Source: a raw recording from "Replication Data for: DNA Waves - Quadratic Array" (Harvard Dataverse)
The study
Cell-free polymer physics. Solutions of purified, fluorescently stained DNA are driven by pressure through a square array of fixed micropillars and filmed. DNA length, concentration, buffer and pressure vary between recordings. There are no cells or enzymes.

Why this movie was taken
It is one of a series at different pressures, here nominally 3000 mbar, with phage lambda DNA (48.5 kbp) at 100 ng/uL in 5x TE with beta-mercaptoethanol (inferred 3%). It was not chosen for what it shows and may be uneventful. Grey is DNA-bound dye (YOYO-1 per the paper); brightness roughly follows local DNA amount and illumination. Pillars (pitch about 18 µm) and channel walls are dark. Single widefield view, 10x, about 1.60 µm per pixel, mid-array (inferred from the file name). 225 consecutive raw frames, 21.0 ms apart, 19 ms exposure, from 27.62 to 32.33 s of a 60 s recording. Flow direction along the channel and pressure switching times are not recorded. Fluid can pass several pillars between frames, so apparent motion may mislead. Single molecules are not resolved. Contrast is fixed within this movie (gamma 0.8), so brightness cannot be compared between movies.

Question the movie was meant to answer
How is the DNA distributed among the pillars at this pressure, and does that distribution change over time?

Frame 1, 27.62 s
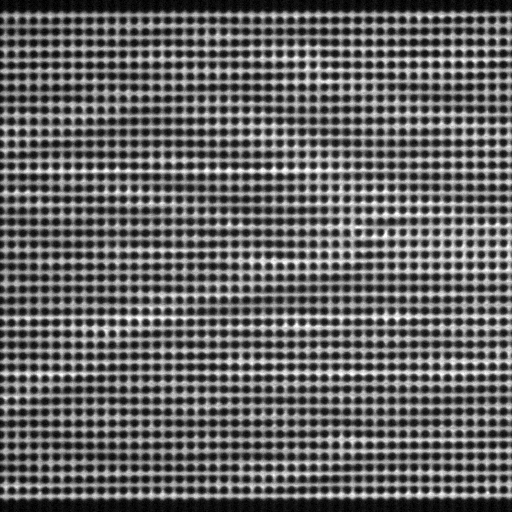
The system is a crowded solution of lambda DNA pushed through a square forest of fixed pillars, with no cells or enzymes to act on it. At rest each 48.5 kbp molecule is a random coil roughly a micrometre or two across. At 100 ng/uL the coils are probably just about touching: related work puts 400 ng/uL at about four times the overlap concentration [PMC10893274]. The solution is therefore viscoelastic. Fluid speeding through the gaps and around the pillars can stretch coils faster than they relax. The stored tension pulls back on the flow, and in other polymer solutions this can make flow unsteady even where inertia is negligible. The salty 5x TE screens the DNA's charge, and beta-mercaptoethanol limits light damage to the dyed DNA. The experiment asks whether strong driving leaves DNA evenly spread or sorts it in space and time.

Here DNA fills the whole array but unevenly. It is richest in the open lanes running along the channel, some enriched for tens of pillars beside poorer neighbours, although fast streaks may be drawn out during the exposure. The gaps between successive pillars within a row are often dimmer. In other square arrays these gaps hold slow, DNA-poor vortices [PMC10893274], which would fit. The better-filled gaps are not scattered at random: some line up in a faint, narrow oblique line across neighbouring rows, so rows are already coordinated. One frame cannot show flow, and uneven illumination may contribute to the broadest differences.

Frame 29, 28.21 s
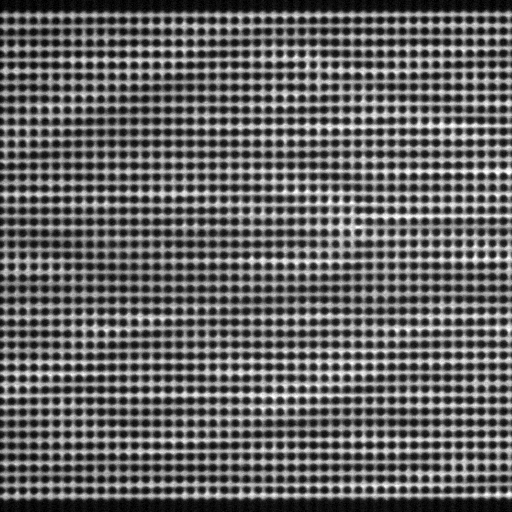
The DNA does not hold a steady pattern: it repeatedly gathers into broad oblique bands that enter at the upstream end and sweep toward one wall, each lasting about 0.2 s. DNA streaks in the lanes drift one way along the channel at roughly 15 mm/s, which fixes upstream. The first band thickens from 27.73 s, spans most of the imaged length by 27.81 s, reaches the wall and leaves only a rich patch there by 27.91 s. A weaker one crosses from 28.02 s and has faded by 28.21 s. At a fixed column each moves about two rows per 21 ms, equivalent to roughly 4–5 mm/s along the rows. Lane fluid therefore outruns the bands and must pass through them. Within a band DNA also fills the gaps between successive pillars; elsewhere it stays mostly in the lanes.

Fixed illumination cannot make bands move. Stretched coils probably store elastic stress that destabilises the flow. In other square arrays, DNA accumulates in the vortices between pillars and is then shed, in repeated cycles [PMC10893274]. Uneven DNA arriving from upstream remains possible. A few small enriched spots stay at the same pillars throughout, probably pinned by a defect or trapped material. The bands so far sweep toward the wall farther from the brightest of them.

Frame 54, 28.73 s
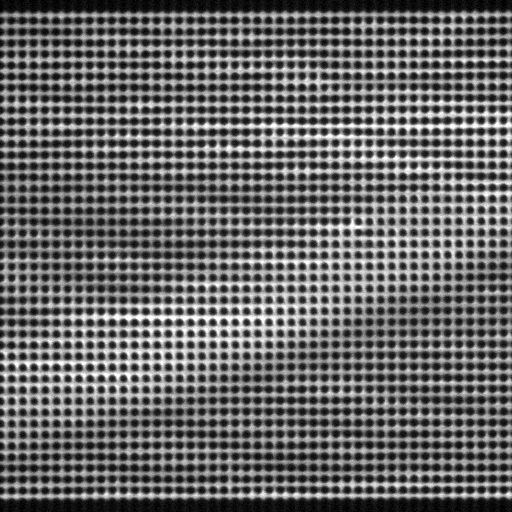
The DNA keeps cycling between a lane-dominated state and collective oblique bands, and the latest band is the strongest of this interval. A tilted band present at 28.38 s is thinner by 28.46 s, but a strip of it continues to the far wall, the one away from the brightest pinned spot, and disappears only at about 28.54 s. By 28.57 s the DNA is back mainly in weak lanes. From 28.61 to 28.69 s an enriched arm with the opposite tilt lies on the pinned-spot side and moves about two rows per 21 ms toward the wall nearer the spot, so opposite tilts travel sideways in opposite directions. Both motions fit patterns advancing downstream. From 28.67 s a new band of the first tilt enters upstream, and by 28.73 s it crosses almost the whole imaged length at a shallow angle, filling the gaps between successive pillars, with DNA-poorer zones on both flanks.

Those flanks suggest local redistribution, though uneven DNA carried in from upstream is not excluded. Neighbouring rows act together, probably because elastic stress couples them. With circular pillars, other work reports two mirror-image kinds of DNA wave [PMC10603618], which these two tilts resemble. DNA-rich fluid is also more elastic, which could reinforce a band.

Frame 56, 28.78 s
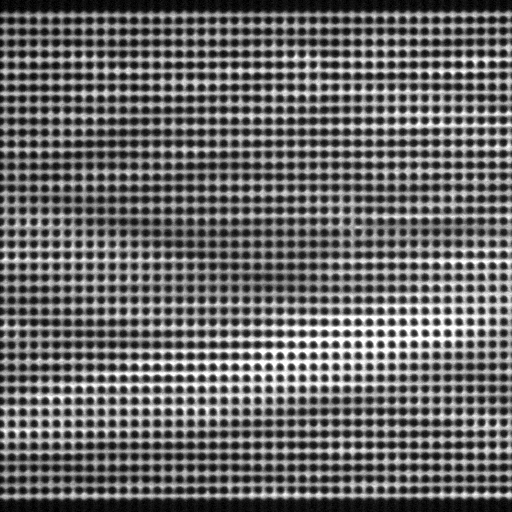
The dense DNA band travels along the channel as one structure, now much faster than the bands before it. Along a given row its richest part shifts the same way in both consecutive 21 ms steps, by roughly 8 pillars each, and the DNA-poor zone behind it shifts too. At a fixed column this is a sideways move of about two to three rows per step toward the wall farther from the pinned spot. Ahead of it, poor fluid confined mostly to lanes gives way to rich fluid filling the gaps within rows. The spot pinned at one pillar stays put, so the array itself has not moved.

This implies a pattern speed near 7 mm/s along the rows, which need not equal the fluid speed: lane streaks typically move faster, near 15 mm/s. At that lane speed DNA would pass a pillar in just over a millisecond, far less than the tens of milliseconds or more λ coils typically need to relax (1.43 s was used for a fourfold denser solution [PMC10603618, PMC10893274]). Stretch could therefore accumulate from pillar to pillar. A milder rich arm with the opposite tilt now enters behind the depleted zone, so both orientations coexist at the upstream end. Whether the bands form here or upstream remains open.

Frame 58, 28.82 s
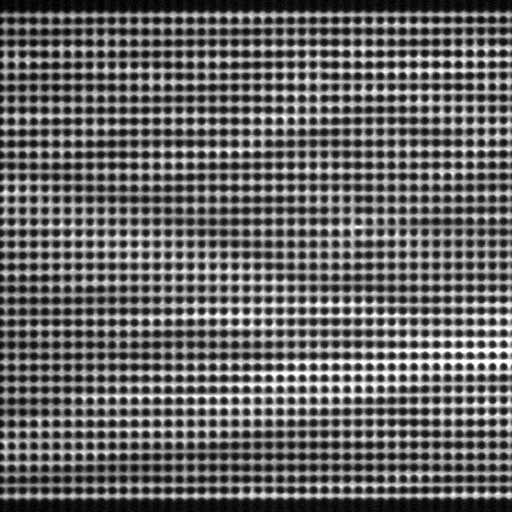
The dense DNA band keeps travelling and loses contrast as it goes. Its richest stretch reaches the downstream end of the view within one 21 ms step, and by 28.82 s the remainder is weaker, with DNA held more in the lanes and less in the gaps within rows. At a fixed pillar column the band has shifted two to three rows in the two steps, toward the wall farther from the pinned spot, about half its earlier rate. A tilted band carried along the channel would do the same, so DNA need not have moved sideways. The slowing as it nears the wall is probably why the band lies flatter; other work also reports waves flattening near channel walls [PMC10603618].

Behind it, the opposite-tilt arm lengthens downstream and edges toward the pinned-spot side, so it closes on the band like the second limb of a V and covers much of the former depleted zone. λ DNA diffuses only a fraction of a micrometre in 42 ms, so flow must be redistributing it. Part of the fading may simply be the richest section leaving view, but the band weakens along its whole length. The pinned spot has not moved.

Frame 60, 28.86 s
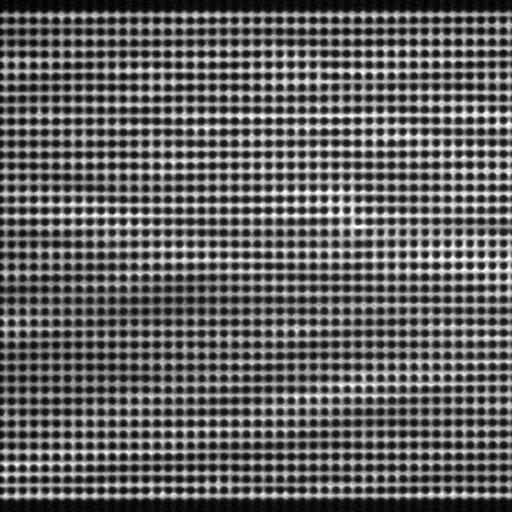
The dense DNA band fades out near the far wall, and the solution returns to shorter, weaker rich patches rather than a uniform spread. A thin remnant still slopes across much of the imaged length at 28.86 s and has moved only about a row per step. The band therefore loses its DNA excess in place as it stalls beside the wall, not only by leaving the view. The opposite-tilt arm behind it also fades.

By 28.84 s a broad DNA-poor zone occupies the upstream part of the same half of the channel, and by 28.86 s it is larger and deeper, depleted in lanes as well as in gaps. Fluid this poor in both places is not just DNA moved from gaps into neighbouring lanes; the DNA has gone downstream or was never supplied. Milder rich patches now lie mid-channel, including one around the pinned spot. There, gaps just upstream are well filled, so a fixed defect may locally alter the flow. Alternating rich and poor fluid supports repeated passing fluctuations, probably elastic in origin, but not a regular wave.

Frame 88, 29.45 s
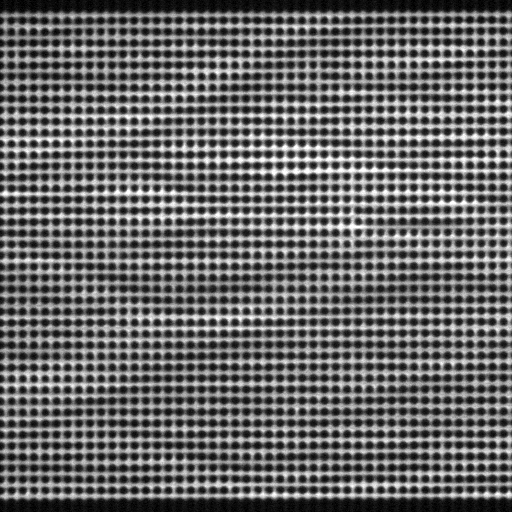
The DNA stays unsteady, switching between lane-dominated states and oblique bands without settling into either. At 28.97 s rich lanes fill much of mid-channel while an oblique patch lies near the wall on the pinned-spot side. By 29.05 s two separate patches slope opposite ways. The one in the far half grows into a long oblique band that sweeps to the far wall by about 29.22 s, advancing only about 3 mm/s along the rows, while the other slides toward the near wall. By 29.26 s only weaker fragments remain. By 29.45 s the DNA is richest in long lanes in the half holding the pinned spot, while a faint oblique line of filled gaps is already present in the other half.

Lane fluid at 15 mm/s or more would cross this view in about 0.05 s, so these patterns persist while the lane fluid is replaced several times. The fluctuations therefore keep being supplied or regenerated, with no clear trend. Simultaneous opposite tilts argue against a single plane wave and fit the paired mirror-image waves reported around circular pillars [PMC10603618]; different parts of the channel probably fluctuate semi-independently under elastic stress. The pinned spot persists even in DNA-poor fluid.

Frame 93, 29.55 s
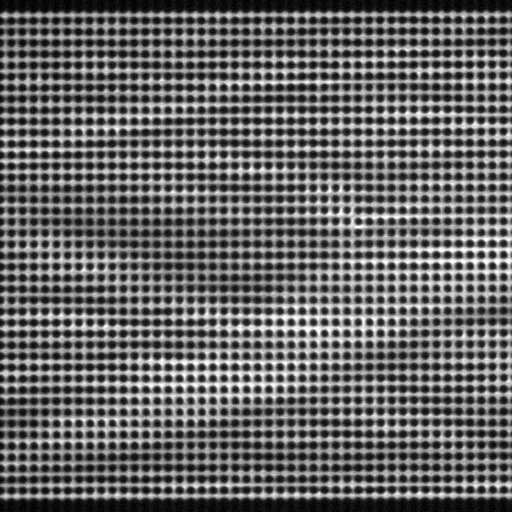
The DNA assembles another dense oblique band, and this time the build-up can be followed in view. At 29.47 s DNA still fills long lanes on the pinned-spot side, while toward the other wall there is a thin, faint oblique line of filled gaps. By 29.49 s it has become an irregular tilted band, and by 29.51 s it spans most of the imaged length. By 29.53–29.55 s it is broad, fills the gaps within rows, and has a growing DNA-poor zone upstream. A weaker arm with the opposite tilt enters behind that zone at the same time.

The band travels downstream and, at a fixed column, shifts about two to three rows per step toward the wall farther from the pinned spot, as before. Along a row it advances roughly 3–5 pillars per step, about 3–4 mm/s, so pattern speed differs between bands.

Strengthening while it travels favours local gathering, probably by elastic stress slowing and diverting neighbouring lanes, though richer fluid entering from upstream may contribute. Just upstream of the pinned spot, gaps are again well filled at 29.55 s.

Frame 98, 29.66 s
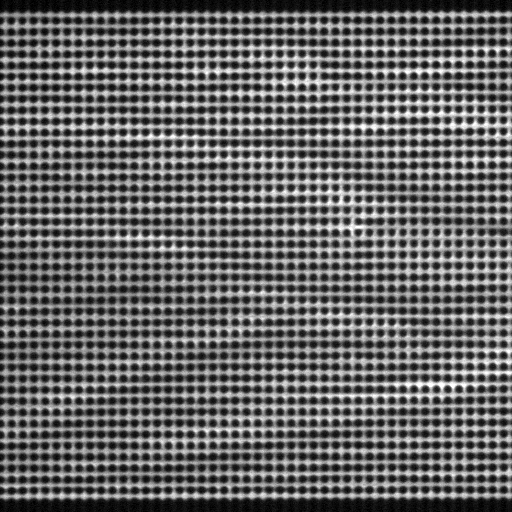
The DNA band outlives its dense phase only briefly: it slows toward the far wall, breaks into pieces and leaves a more even solution with short, weak patches. At 29.58 s it is still broad and continuous, with gaps within rows well filled. By 29.60 s its richest part is near the downstream end, and the opposite-tilt arm behind it has grown across the formerly DNA-poor zone and nearly meets the band, forming a V. By 29.62 s lane-like fragments alternate with poorer rows, and at 29.66 s only a modest remnant lies near the exit. At a fixed column the band moves only one to two rows per step, equivalent to about 2–4 mm/s along the rows, while the arm creeps about one row per step the other way. Both limbs fade together within view, so the DNA-filled gaps probably empty again into passing lane fluid, in addition to export.

Not all enrichment travels. On the pinned-spot side, a patch nearer the wall stays at almost the same pillars from 29.62 to 29.66 s. The pinned spot and the gaps just upstream dim, then brighten again by 29.66 s. Local defects may therefore slow or intermittently collect DNA as the bands pass, though repeated refilling from upstream could look similar.

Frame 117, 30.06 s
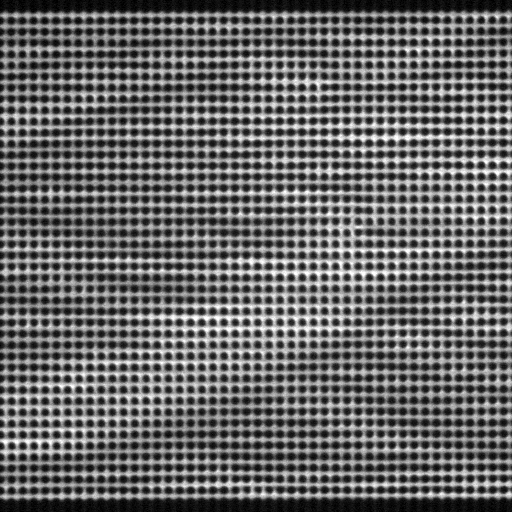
The DNA goes through two more cycles of gathering and dispersal, and both dense bands take the same tilt. Weak patches at 29.72 s become a continuous oblique band by 29.79 s and a narrower, patchier one nearer the wall away from the pinned spot by 29.85 s. By 29.93 s DNA is mostly back in lanes, with a new rich patch near the upstream end on the pinned-spot side. Two roughly parallel bands are present at 30.00 s, that patch having lengthened into the one nearer the spot-side wall. It weakens before passing mid-channel, while the other broadens, and by 30.06 s one broad band dominates, filling the gaps within rows, with poorer, lane-like fluid on its upstream side.

Followed from one exposure to the next, the bands advance at about 4 to 5 mm/s along the rows. The two parallel bands do not visibly merge. Recurrence at a similar place after about 0.27 s suggests repeated elastic instability, perhaps fed by upstream fluctuations, but the varied earlier intervals argue against a steady rhythm. Gaps upstream of the pinned spot stay filled, consistent with a local obstruction.

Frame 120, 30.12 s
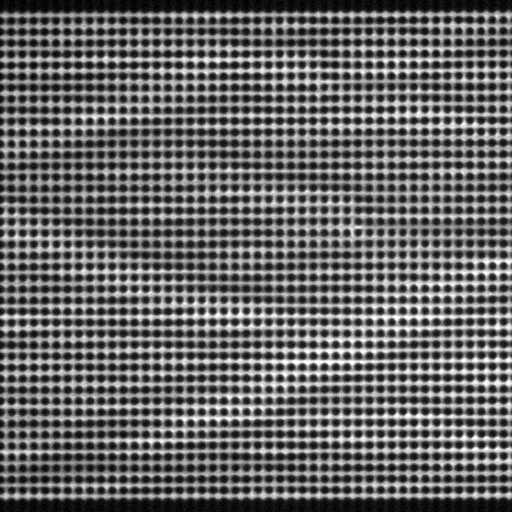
The DNA band moves on, narrows and frays, while a new arm with the opposite tilt comes in behind it. At 30.06 s the band fills gaps across many rows. Its richest part stays dense through 30.10 s, but by 30.12 s only a thinner, patchier strip remains, with poorer rows cut between its rich lanes. At mid-view the band shifts about three rows per step toward the wall farther from the pinned spot, equivalent to roughly 5 mm/s along the rows.

The new arm first shows at 30.10 s. By 30.12 s it is a slanted patch filling gaps within rows where fluid was poor and lane-like, and it drifts slowly the opposite way, toward the spot-side wall. The two tilts nearly meet mid-channel. Other work reports two mirror-image kinds of DNA wave around circular pillars [PMC10603618], so the V is probably one of each rather than a single band bent by unequal lane speeds, though bending is not excluded.

Upstream of the pinned spot, gaps remain filled after the main band has moved away, while fluid downstream is poorer, strengthening the case for a local obstruction.

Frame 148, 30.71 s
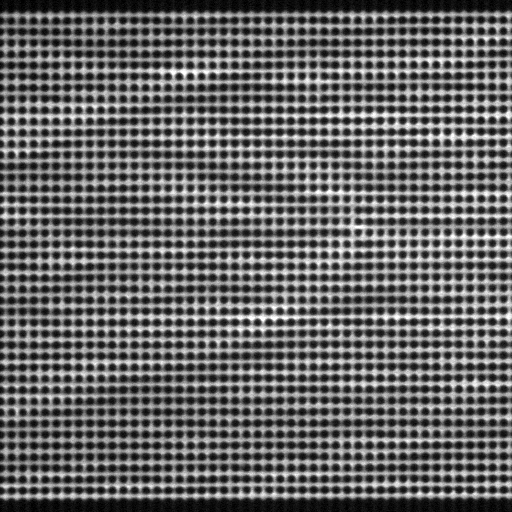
The DNA passes through its quietest stretch so far, with only thin, faint oblique bands, while an enrichment just upstream of the pinned spot stands at the same pillars throughout. The opposite-tilt arm of the V is gone by 30.23 s, leaving a band with the usual tilt. By 30.31 s a longer, patchier band crosses much of the channel through the pinned spot, then largely breaks up by 30.42 s. Thin bands return on both sides of the channel from 30.46 to 30.52 s, and by 30.71 s only shorter patches and lanes remain. Strongly filled gaps occupy no more than about 4% of the array at any moment, against up to a fifth in the dense bands.

The gaps within a few pillars upstream of the spot hold roughly 1.4 to 1.5 times as much signal as a typical gap even at 30.31 s, when the wider wedge around them is weak. Travelling patches would have left in that time, so the spot probably obstructs a gap and slows or diverts stretched DNA, as obstacles can in other polymer solutions. The wedge's longer arms come and go. At about 30.50 s two weak bands of opposite tilt converge near the spot, so passing bands probably supply the arms. Fluid downstream is not consistently poorer: some gaps there are filled by 30.71 s.

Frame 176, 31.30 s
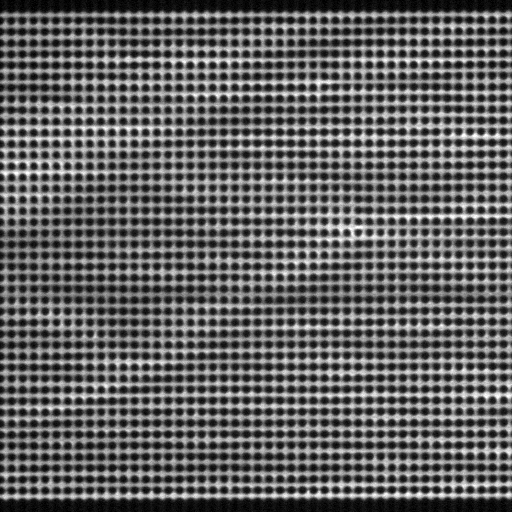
The DNA gathers into one of the broadest bands so far, returns to a fragmented state, then begins to gather again. The band enters upstream at about 30.77 s already rich and is densest at 30.83–30.85 s. At 30.82 s it crosses the imaged length through the pinned spot, filling gaps within many rows, with a large DNA-poor zone on its downstream side. By 30.90 s the same band lies nearer the far wall, is narrower and shallower, and has depletion upstream. Its downstream part has shifted about 11 rows but its upstream part only about 6, so simple translation fails. The upstream part is already beside the wall and stalls there, which flattens the band; unequal lane speeds could add to this. It advances at about 6 mm/s along the rows and fades near the wall by about 30.96 s. At 31.01 s only lanes and short patches remain, and from 31.17 to 31.25 s thin bands cross the far half. By 31.30 s a rich oblique band is entering upstream on the pinned-spot side, beside poorer fluid.

The wedge upstream of the pinned spot changes shape around a constant core: its wider part is weak at 31.01 s, mostly one-armed at 31.11 s, and compact and rich at 31.30 s. Its return to the same pillars favours an obstruction, probably modulated by passing bands.

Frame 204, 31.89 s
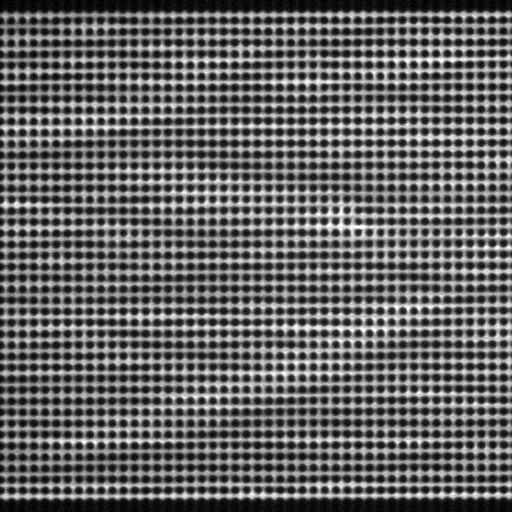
The DNA gathers three times, first on the pinned-spot side and then twice in the opposite half, each time with the usual tilt. From 31.32 to 31.38 s a dense band fills gaps across the spot-side half, sweeps to mid-channel and breaks up by about 31.42 s, leaving rich lanes mid-channel. Rich lanes surround the pinned spot at 31.49 s. A second band starts in the far half at about 31.51 s, is dense by 31.59–31.66 s with filled gaps within rows, and has largely gone by 31.70 s. A weaker, thinner band occupies a similar place by 31.78 s. It can be followed to 31.89 s and advances only about 2 mm/s along the rows, half the speed of the denser band before it.

Denser bands thus seem to travel faster, which would fit a pattern driven by stored elastic stress rather than passive drift, though other causes are possible. The repeats, about 0.19 s apart in the far half, fit irregular fluctuations, probably elastic.

The arms of the enrichment upstream of the pinned spot switch sides: its filled gaps lean toward the far wall at 31.78 s and the nearer wall at 31.89 s. The first arm is the upper end of the passing weak band and the second is a short arm of opposite tilt. A fixed obstruction probably anchors the tip while passing patterns add each arm.

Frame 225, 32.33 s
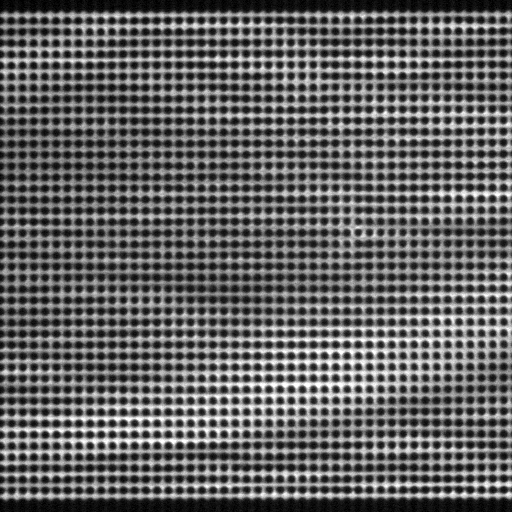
The DNA gathers into one of the densest bands of the recording, which sweeps from the pinned-spot side into the opposite half of the channel. It can be followed throughout: a slanted patch on the pinned-spot side from about 31.95 s thickens through 32.04 s, is a continuous dense band by 32.12 s, broadens and splits into two strands by 32.18 s, crosses the pinned spot by 32.25 s and is shallower by 32.33 s, with a large DNA-poor zone upstream.

It shifts roughly 20 rows at mid-channel in 0.21 s. At first it advances only about 2 mm/s along the rows, but about 7 mm/s once it is dense and shallow in the far half. Lane fluid crosses the view several times in that period, so the band must keep reforming from new DNA or extend far upstream. Its flattening fits slowing near the wall, probably coupled to elastic stress.

The wider wedge upstream of the pinned spot strengthens as the band passes and is weak by 32.33 s, but the gaps closest to the spot remain richer than a typical gap even then. The spot therefore keeps a small standing store of DNA whose outer part is intermittent. The DNA never settles, and I see no steady trend over these 4.7 s.

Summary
Pressure drives flexible λ-DNA coils, near their overlap concentration, around pillars, probably stretching them faster than they relax. Stored elastic tension then likely destabilises the flow, so DNA accumulates in and empties from the gaps within rows. Diffusion is far too slow to explain the changes.

At 27.62 s DNA lay mainly in uneven lanes, with one faint oblique line of filled gaps. From 27.73 s it repeatedly gathered into oblique bands that filled the gaps, bordered DNA-poor zones and swept sideways to a wall. Dense bands appeared at 27.79–27.91, 28.69–28.82, 29.51–29.60, 30.00–30.10, 30.77–30.92, 31.32–31.38, 31.59–31.66 and 32.05–32.33 s. Fragmented or lane-like states came between them, as at 28.57, 29.72, 30.71 and 31.01 s. Bands advanced along the rows at about 2–7.5 mm/s, slower than lane streaks at typically 15–20 mm/s. Several strengthened in view and faded near the far wall. A pinned spot kept a small standing DNA enrichment just upstream, with intermittent outer arms.

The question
DNA occupies the whole array at this pressure but is uneven: lanes are usually richer, and transient oblique bands also fill the gaps within rows, by about half above their own average. The distribution changes within tens of milliseconds, without settling or a visible trend over 4.7 s. Bands return irregularly, on average about every third of a second in the far half. The movie answers both parts clearly as description: compare lanes at 27.62 s, bands at 28.82, 29.55 and 32.33 s, and scattered patches at 30.71 s.

Recordings at other pressures help. Strongly filled gaps cover about 5% of the array here, 0.4% at 1500 mbar and essentially none at 522 or 222 mbar, so the bands grow with pressure in this series, one recording each. Mechanism is answered only partly: stress is not measured, lane speed is an estimate, and bands may form here or arrive from upstream. Brightness gives relative DNA amount.

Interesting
1. Denser bands travel faster along the rows, about 2 mm/s for the faintest and 7 mm/s for the densest, and lane streaks outrun nearly all of them. The bands therefore look like waves of gap filling that DNA passes through, rather than carried blobs. The ranking is clear across the twelve bands tracked, the cause unsure. Test with tracer beads and faster imaging.

2. Two tilts move sideways in opposite directions and sometimes meet as a V (28.82, 29.60, 30.12 s). Other work reports both mirror-image waves with equal probability around circular pillars [PMC10603618]. Here one tilt dominates: about 90% of strongly filled gaps in the half away from the pinned spot and about 70% in the other. The defect may bias the choice, since these waves are highly sensitive to disorder in the array [PMC10893274]. The preference is clear, its cause unsure. Test with reversed flow and a defect-free array.

3. Gaps just upstream of the pinned spot hold about 1.5 times as much signal as a typical gap in every frame on average, never less than 1.2 times, with arms that change sides as bands pass (31.78–31.89 s). An obstruction may make a slow, elastic region there. The enrichment is well supported; obstruction is a moderate inference. The same spot is bright at 1500 mbar but not at 522 or 222 mbar, so it may be material trapped later or under strong flow. Test by blocking a gap deliberately and comparing viscous Newtonian fluid.

